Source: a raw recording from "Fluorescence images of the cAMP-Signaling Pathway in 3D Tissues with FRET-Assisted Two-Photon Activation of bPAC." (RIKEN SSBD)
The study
The authors fuse the light-activated adenylyl cyclase bPAC to mTFP1, which absorbs two-photon light and passes energy to bPAC by FRET, so that cAMP production can be aimed at chosen cells in 3D tissue. PKA activity is read in MDCK cysts and mouse liver.

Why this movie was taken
One of several liver trials; controls lack 2pabPAC or carry its Y72L mutant. Hepatocytes (in vivo, inferred) carry 2pabPAC and the PKA FRET sensor Booster-PKA. Two-photon imaging at 1040 nm; mean of 5 central planes 2 µm apart; 0.530 µm/pixel. Left: sensor brightness. Right: smoothed acceptor/donor ratio (channel identity inferred) over the baseline median, shaded by brightness, blue 0.85 through cyan, green and yellow to red 1.45 or more; higher means more PKA activity. Three runs of 5 frames, 30 s apart: baseline, 0-121 s; after local two-photon stimulation of 3 cells (per file name), 438-559 s; after whole-field one-photon light (mercury lamp, inferred), 648-768 s. One black frame marks each unequal pause, when light was presumably given. Exact times, doses and targets are unknown. No motion or bleaching correction; bleaching can shift the ratio slowly.

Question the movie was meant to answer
Does PKA activity change after each kind of light, and in which cells?

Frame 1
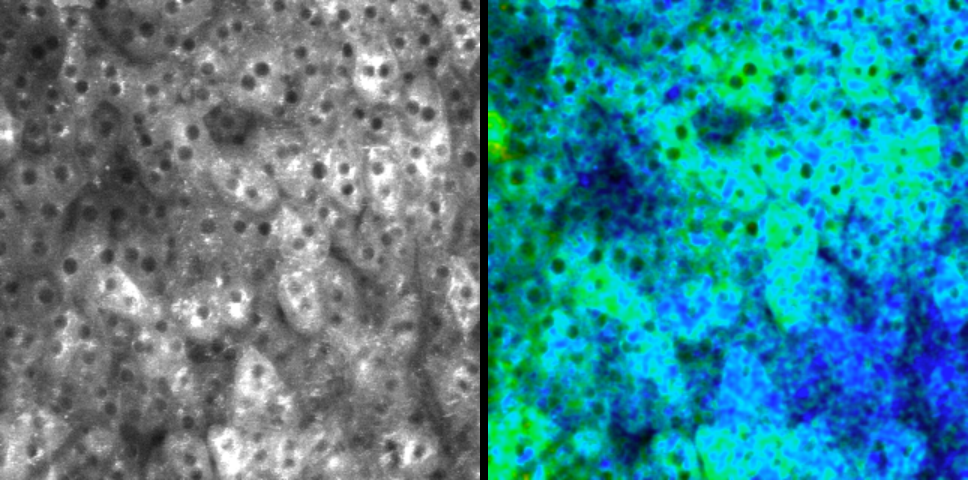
Hepatocytes fill this field of liver as a packed sheet of polygonal cells, many with two round nuclei. The nuclei look dark because Booster-PKA sits mainly in the cytoplasm, and the narrow dark clefts between cells are probably sinusoids. Sensor brightness varies from cell to cell, so neighbouring hepatocytes carry unequal amounts of reporter. How much 2pabPAC each carries is not shown.

In normal liver, glucagon acts through Gs and adenylyl cyclase to raise cAMP. cAMP frees PKA's catalytic subunits, which promote glycogen breakdown and glucose output, while phosphodiesterases and phosphatases reset the pathway. Here light will replace the hormone: bPAC makes cAMP directly, and PKA phosphorylation of the sensor should raise its ratio. Aiming at three cells asks whether the response stays within them or spreads, since hepatocytes are coupled by gap junctions, which in general can pass cAMP [PMC3887319]. Whole-field light then asks which cells can respond at all.

At this point the tissue is at rest. Most cells lie near the middle or lower part of the ratio scale. Only a partly visible cell at the field's edge reads higher, near 1.2, and its position makes it a poor guide to PKA activity. The ratio falls broadly across many cells toward one corner. Such a gradient, ignoring cell borders, may reflect uneven optics or background rather than graded PKA activity; a control liver without 2pabPAC shows one as well. Each cell is therefore best compared with itself later.

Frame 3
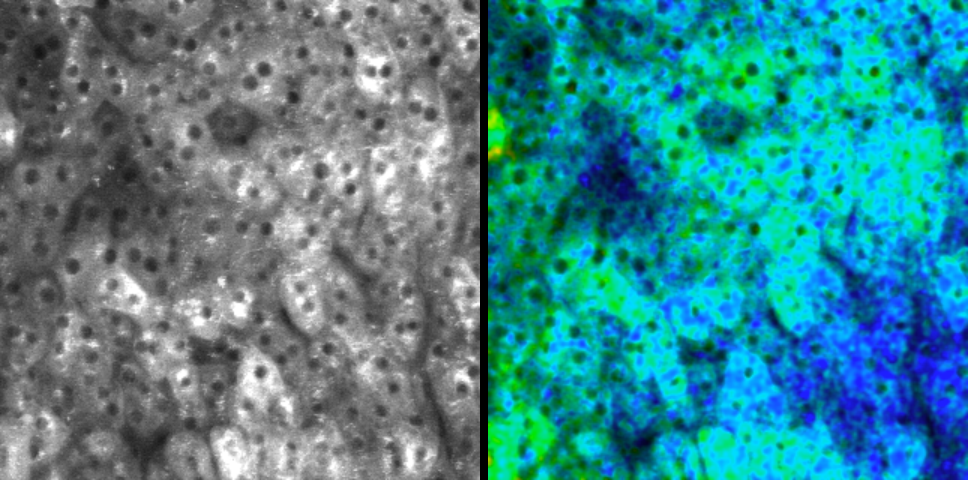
PKA activity in the hepatocytes stays at its resting level through this baseline: over about 60 s of true time no cell or group of cells shows a sustained rise in the Booster-PKA ratio, and the typical ratio moves by less than 0.01. That suggests cAMP production and breakdown are in balance. It also suggests that the 1040 nm light used to read the sensor is not driving 2pabPAC enough to register, although how much enzyme these cells carry is still unknown. Rest need not mean zero drive: in neurons, unmodified bPAC raises PKA activity even in the dark [PMC8522238].

The differences between cells and the broad fall in ratio toward one corner persist, as expected of fixed optical or expression differences, though stable differences in PKA tone are not excluded. The cell at the field's edge stays high. Some nuclei and clefts come into or leave view, probably because the living tissue shifts slightly in depth, so small changes at cell borders should not be read as signalling.

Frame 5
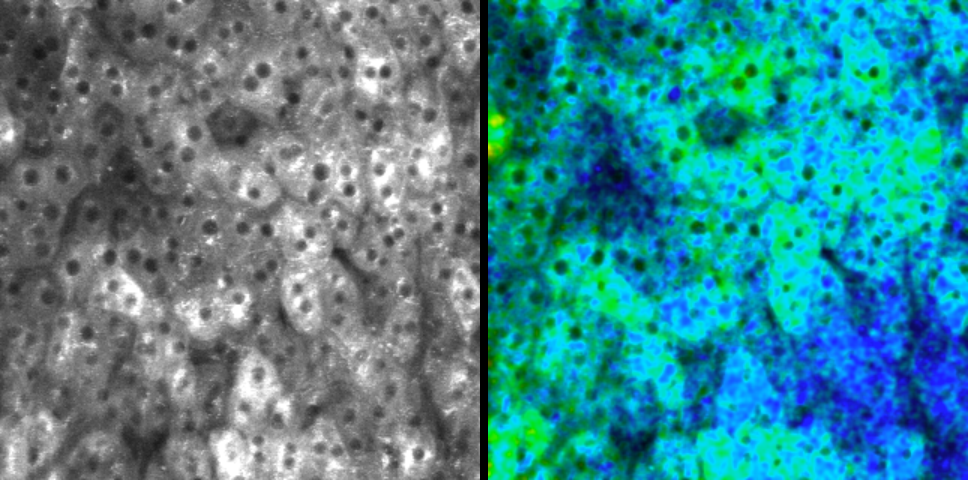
The hepatocytes are still at rest at the end of the 121 s baseline, before any activating light.

Across these frames no hepatocyte shows a clear, cell-wide rise in the Booster-PKA ratio. The elongated profile beside a dark cleft varies by only about 0.02, although its nuclei and the cleft have come into sharper view. Small shifts in tissue depth therefore change what is seen without changing the ratio much. The low-ratio corner stays low, and the edge cell stays high without its signal spreading to neighbours.

Two minutes of imaging thus gives no sign that 1040 nm readout light drives enough cAMP production to activate PKA detectably. A response to the coming local stimulation should stand out as a whole-cell rise above these small fluctuations.

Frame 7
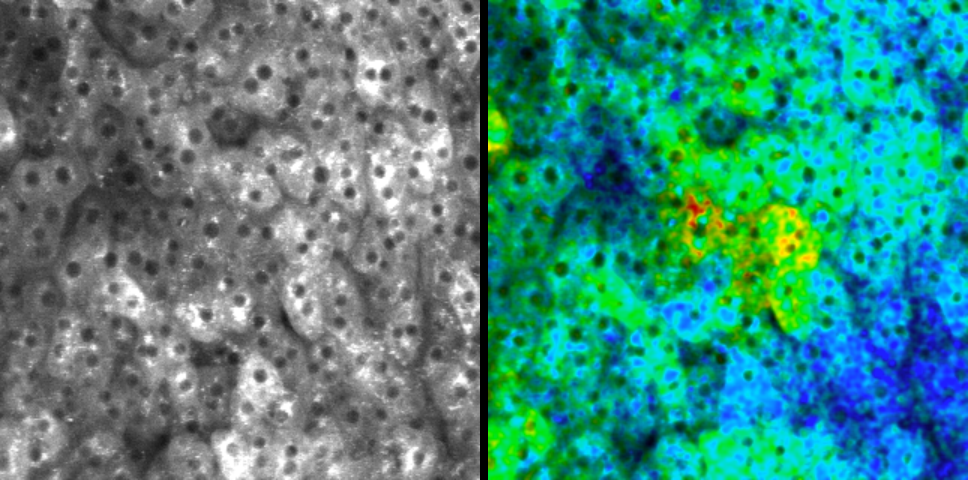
Local two-photon stimulation has been followed by PKA activation in a compact group of adjoining hepatocytes. This is the first frame after the pause, near 438 s, so the onset was missed. Light-driven bPAC probably raised cAMP, freeing PKA's catalytic subunits to phosphorylate the sensor.

The Booster-PKA ratio rises by about 0.15 to 0.2 through whole cell bodies, far beyond baseline flicker, while sensor brightness changes little, so focus drift is an unlikely cause. The dataset's Y72L and no-2pabPAC control movies show no such patch after the same step, which argues against local bleaching or heating. The highest values lie in dim cells, where the ratio is noisier.

The elongated profile beside the cleft now looks like two hepatocytes, the upper responding more strongly than the lower. The raised patch covers roughly 4,000 to 6,000 µm², well over three hepatocytes. Beyond its edge the rise drops within about 10 µm to 0.05, and far away to about 0.02. cAMP may have passed through gap junctions, or light may have reached untargeted cells. A pocket the size of a small hepatocyte, bordered by responders on several sides, does not rise and even reads slightly lower. Neither cAMP entry nor spilled light has visibly activated it, unless a local loss of acceptor signal hides a small response. A small patch at the field's far edge also reads about 0.12 higher, perhaps from tissue shift.

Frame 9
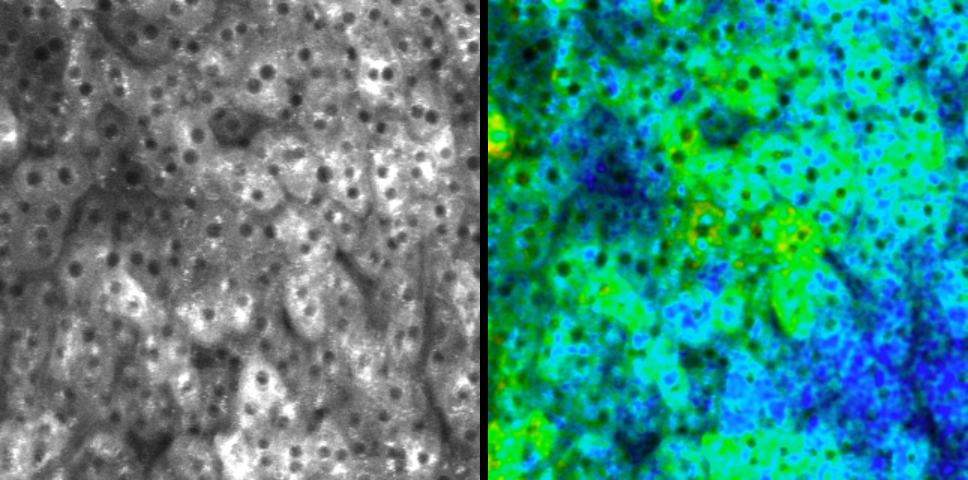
The stimulated hepatocytes are now switching PKA signalling off. Over about 60 s of true time (438 to 498 s), the Booster-PKA ratio falls in steps through the whole group, which loses a little over 40% of its rise above the distant tissue. The upper cell of the pair drops most clearly and the lower one less, so they become more alike; the dim cells beside them also lose their highest values. All still read above most of their surroundings, so recovery is incomplete.

In other work, bPAC shuts off with a time constant near 10 s in the dark [PMC8522238]. Phosphodiesterases are then probably clearing cAMP while phosphatases dephosphorylate the sensor. Leakage through gap junctions could also dilute cAMP, but no advancing rise appears in bordering cells, so any spread was early or below detection. The pocket that failed to respond stays low and drops a little further, so it receives no late cAMP that the sensor can detect.

The reversal makes lasting bleaching an unlikely main cause of the group's rise, and a reversible light effect on the fluorophores is unlikely too, since the Y72L control shows no such pulse. The raised patch at the far edge does not fall with the group, so it is probably not part of the response. Some clefts sharpen as depth shifts, but whole cells fall with little brightness change.

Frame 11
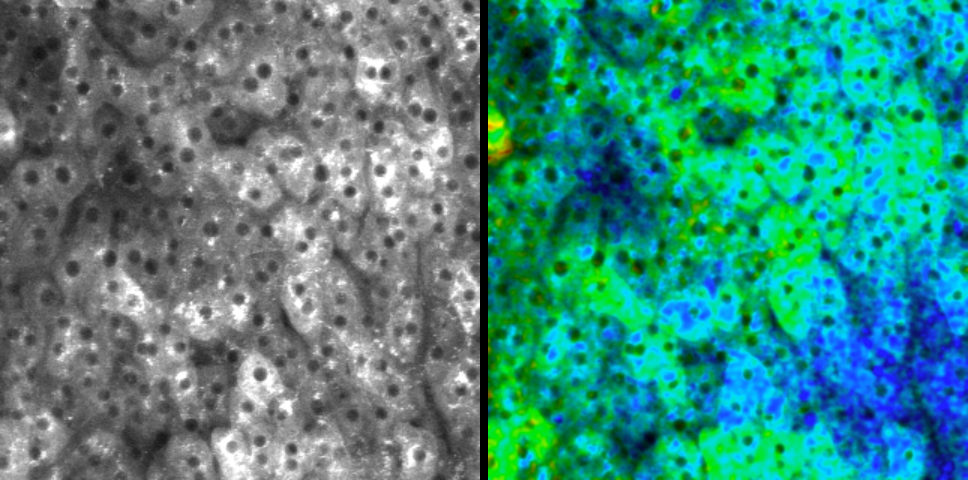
The stimulated hepatocytes are close to switching PKA off, about 60 s of true time after the previous note (498 to 559 s). The lower cell of the pair does most of its falling in the first half of the interval and then nearly levels. The upper cell keeps falling and loses its last high patches, and the dim cells beside them fade towards their surroundings. These unequal tails could reflect different peak cAMP or different phosphodiesterase and phosphatase activity. Relative to distant tissue, the group keeps about a quarter of the rise seen at 438 s. The pair also read slightly above adjoining cells at baseline, so not all of its remaining excess is unfinished recovery.

No bordering cell rises as the group declines, and the unresponsive pocket stays low, so there is still no sign of a delayed wave of cAMP. One binucleate hepatocyte far from the group does climb slowly, to about 0.1 above its baseline. The cells between stay flat while its own outline and nuclei sharpen, so a depth shift or an independent change in PKA tone is likelier than spread. Distant tissue as a whole sits about 0.03 above baseline and does not recover, as slow drift would.

PKA activation here was therefore a transient pulse of minutes, and tissue near the group is mostly, though not fully, reset.

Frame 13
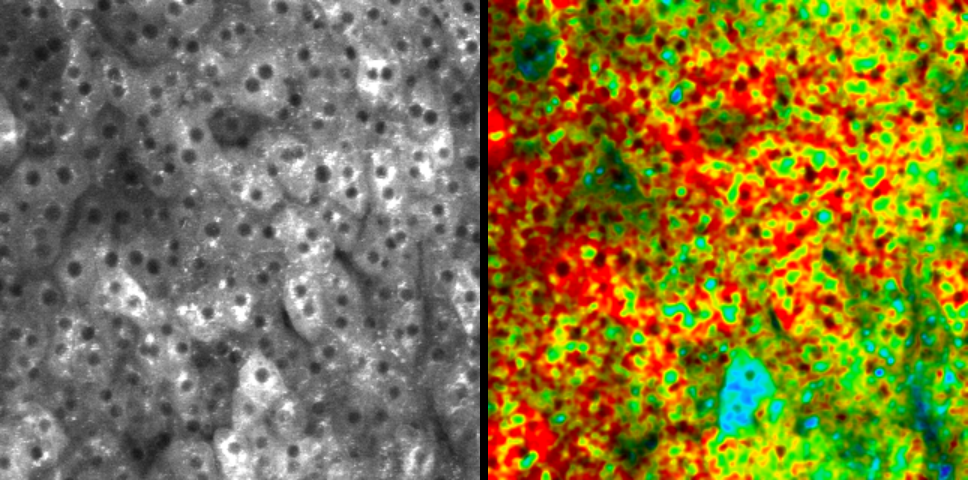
PKA is now active in nearly every hepatocyte. This is the first frame after the presumed whole-field light, near 648 s, so the onset fell in the pause. bPAC probably raised cAMP in all these cells at once. The Booster-PKA ratio climbs by about a third across the tissue, often to the top of the scale, while sensor brightness dips only slightly. In the dataset's control without 2pabPAC, the same step lifts the ratio by only about 0.04. The earlier pair fires again but no longer stands out, so its pathway was not exhausted. The pocket that stayed low after local stimulation now rises with its neighbours, so it carries working sensor and 2pabPAC and probably received little light before. The former low-ratio corner also rises by about a third; its levels look lower because it started lower.

One bright hepatocyte stays near baseline with a sharp border. It carries sensor, so it probably lacks enough 2pabPAC, though an unresponsive sensor is possible. A dim binucleate hepatocyte near another corner also stays low, again with a sharp border. Their silence argues against a general light artefact and shows no effective cAMP entry from active neighbours. That favours stray light over gap-junction spread for the earlier wider patch, if these cells are normally coupled. Other dim cells that look low have risen from a low start. Small low spots within active cells may be autofluorescent granules or unresponsive sensor.

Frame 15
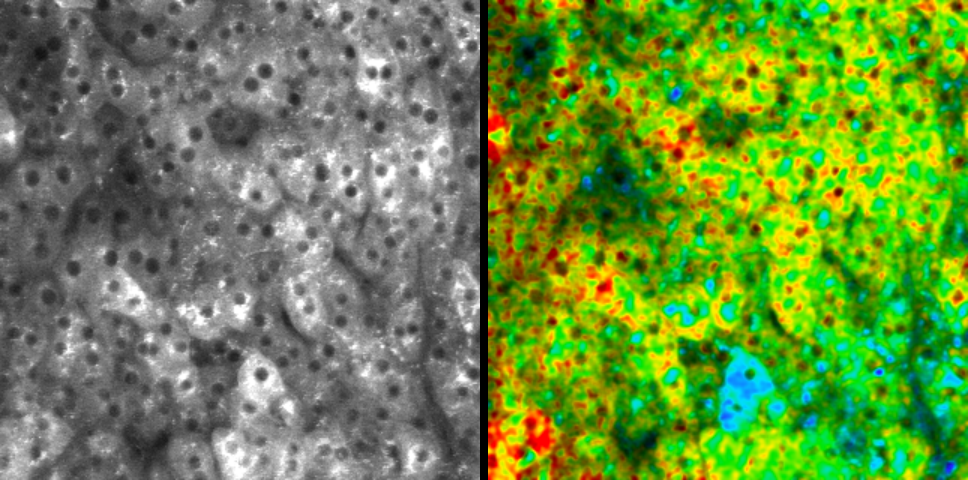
PKA signalling is now switching off across the whole liver field. Over about 60 s of true time (648 to 708 s), the Booster-PKA ratio falls in nearly all activated hepatocytes, modestly at first and then more steeply, leaving roughly 70% of the rise. The slow start may mean that cAMP stayed high enough to keep PKA or the sensor near saturation, but clipping at the top of the scale could also hide early decline. As after local stimulation, phosphodiesterases and phosphatases are probably resetting the pathway once bPAC turns off.

The cells do not reset evenly. The originally stimulated pair falls with its surroundings, whereas a bright hepatocyte in the corner nearest the high-ratio side stays near the top of the scale. It may hold more 2pabPAC or clear cAMP more slowly, but it also began at a higher ratio and was partly clipped, so its true peak is not known. Cells in the low-ratio corner lose about the same share of their rise as the rest.

The silent bright hepatocyte stays low with a sharp border, and the dim silent one also stays well below its neighbours, so even a minute beside active neighbours has not brought in enough cAMP to activate their sensor.

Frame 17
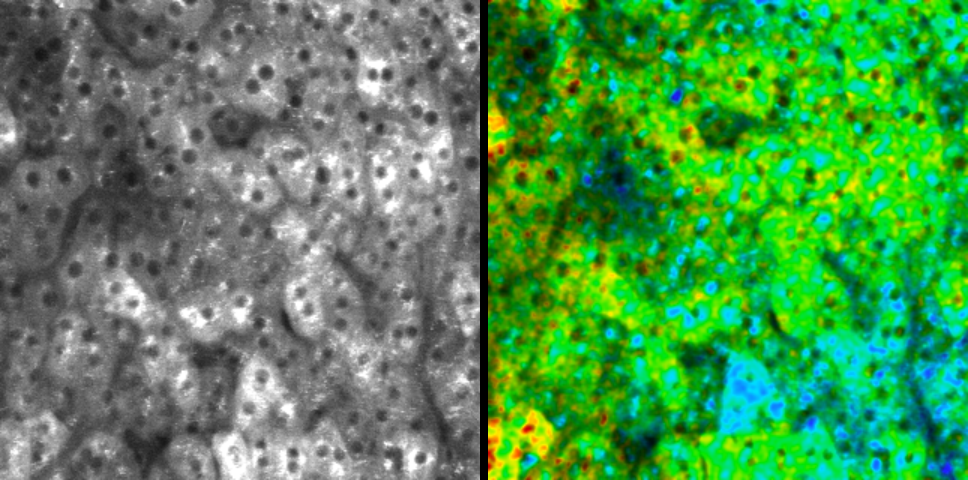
Hepatocytes keep switching PKA off through this last interval (708 to 768 s). The Booster-PKA ratio falls through both halves, a little more slowly in the second, without the near-levelling seen in the lower cell of the pair after local stimulation. Phosphodiesterases and phosphatases are therefore probably still at work. The pair falls steadily and again reads modestly above several neighbours, by about as much as it did at baseline.

Cells in the low-ratio corner look back in the low range because they began there; they keep a similar share of their rise to the rest, a little under half. The bright hepatocyte in the high corner has now begun to decline clearly, and its remaining rise is close to the tissue's. Its delay fits a larger cAMP load or sensor saturation, including clipping of the displayed peak. Much of the field stays raised, a less complete recovery than in the local group; a stronger light dose or loss of cAMP sinks in resting neighbours could explain this, though light timing is unknown.

The silent bright hepatocyte holds flat, only slightly above its pre-light level, with no climb beside its active neighbours. Its small offset is about the size of the step in the control without 2pabPAC, so no cAMP entry needs to be assumed.

Both light treatments were thus followed by reversible PKA activation, local first and then nearly field-wide.

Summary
In hepatocytes, cAMP activates PKA, which promotes glucose release, while phosphodiesterases and phosphatases reset the pathway. Here light-driven bPAC stands in for glucagon, and Booster-PKA reports the kinase. Times below follow frame counts; the labels ignore the unequal pauses.

From 0 to 121 s the hepatocytes rested, with no sustained, cell-wide rise in ratio. By 438 s, after local two-photon stimulation, PKA was active in a compact group of adjoining cells, around a pocket that did not respond. The group declined through 498 s and by 559 s kept about a quarter of its rise above distant tissue, with no advancing rise in bordering cells. By 648 s, after the presumed whole-field light, nearly all hepatocytes were active, including the pocket, many at the top of the scale, while one bright and one dim hepatocyte stayed low. Activity then fell through 768 s, when almost half the rise remained. bPAC shut-off followed by phosphodiesterase and phosphatase action probably explains both declines. Both onsets fell in the pauses and were missed.

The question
Yes, PKA activity rises after each kind of light. After local stimulation (438 s; label 288 s) the clear rise is confined to adjoining hepatocytes, covering well over three cells' area (about 4,000 to 6,000 µm²), and is already falling at label 384 s. After whole-field light (648 s; label 576 s) it includes nearly every hepatocyte except one bright cell and one dim one. The baseline at labels 0 and 192 s gives the comparison.

The movie answers clearly that PKA reporting changes and broadly where, but only partly which cells were activated directly. Targets are unmarked, onsets are missing, and stray light or cAMP transfer could widen the local patch. The dataset's control movies support bPAC as the cause. Without 2pabPAC there is no local response and whole-field light moves the ratio by only about 0.04. With Y72L there is no local response, but whole-field light still activates PKA, as expected if the mutation removes only the two-photon antenna. These are one control movie of each kind.

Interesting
1. Two hepatocytes stay low beside active neighbours after whole-field light, and a pocket within the local group fails to respond to local light yet responds to whole-field light. The two silent cells probably lack 2pabPAC, the pocket probably got little light, and little effective cAMP seems to enter through gap junctions in any of them. I am fairly confident of the silence, less of the cause; the pocket's ratio also dropped slightly, which could hide a small rise. Image 2pabPAC directly, add forskolin to test the sensor, mark the targets, and test coupling with dye transfer or connexin block.

2. Apparent differences between corners are mostly differences in starting ratio: cells in the low-ratio corner rise by about the same third, and recover by about the same share, as the rest. One bright hepatocyte in the high corner does lag at first, but it was clipped at the top of the scale and ends with a rise like the tissue's. A difference in 2pabPAC dose or phosphodiesterase activity is possible but weakly supported. Record unclipped ratios, compare each cell with its own baseline and 2pabPAC level, then inhibit phosphodiesterases.

3. Field-wide activation leaves more residual PKA activity after two minutes than local activation did: just under half the rise, against about 40%, or about a quarter once the slow drift of distant tissue is removed. The same direction appears in two other trials of the dataset. Resting neighbours may act as cAMP sinks, but a larger light dose is at least as likely, and the small lasting step after whole-field light in the control inflates the difference. This is tentative. Deliver matched per-cell doses to one, several or all cells, recording from light onset, with and without gap-junction block.

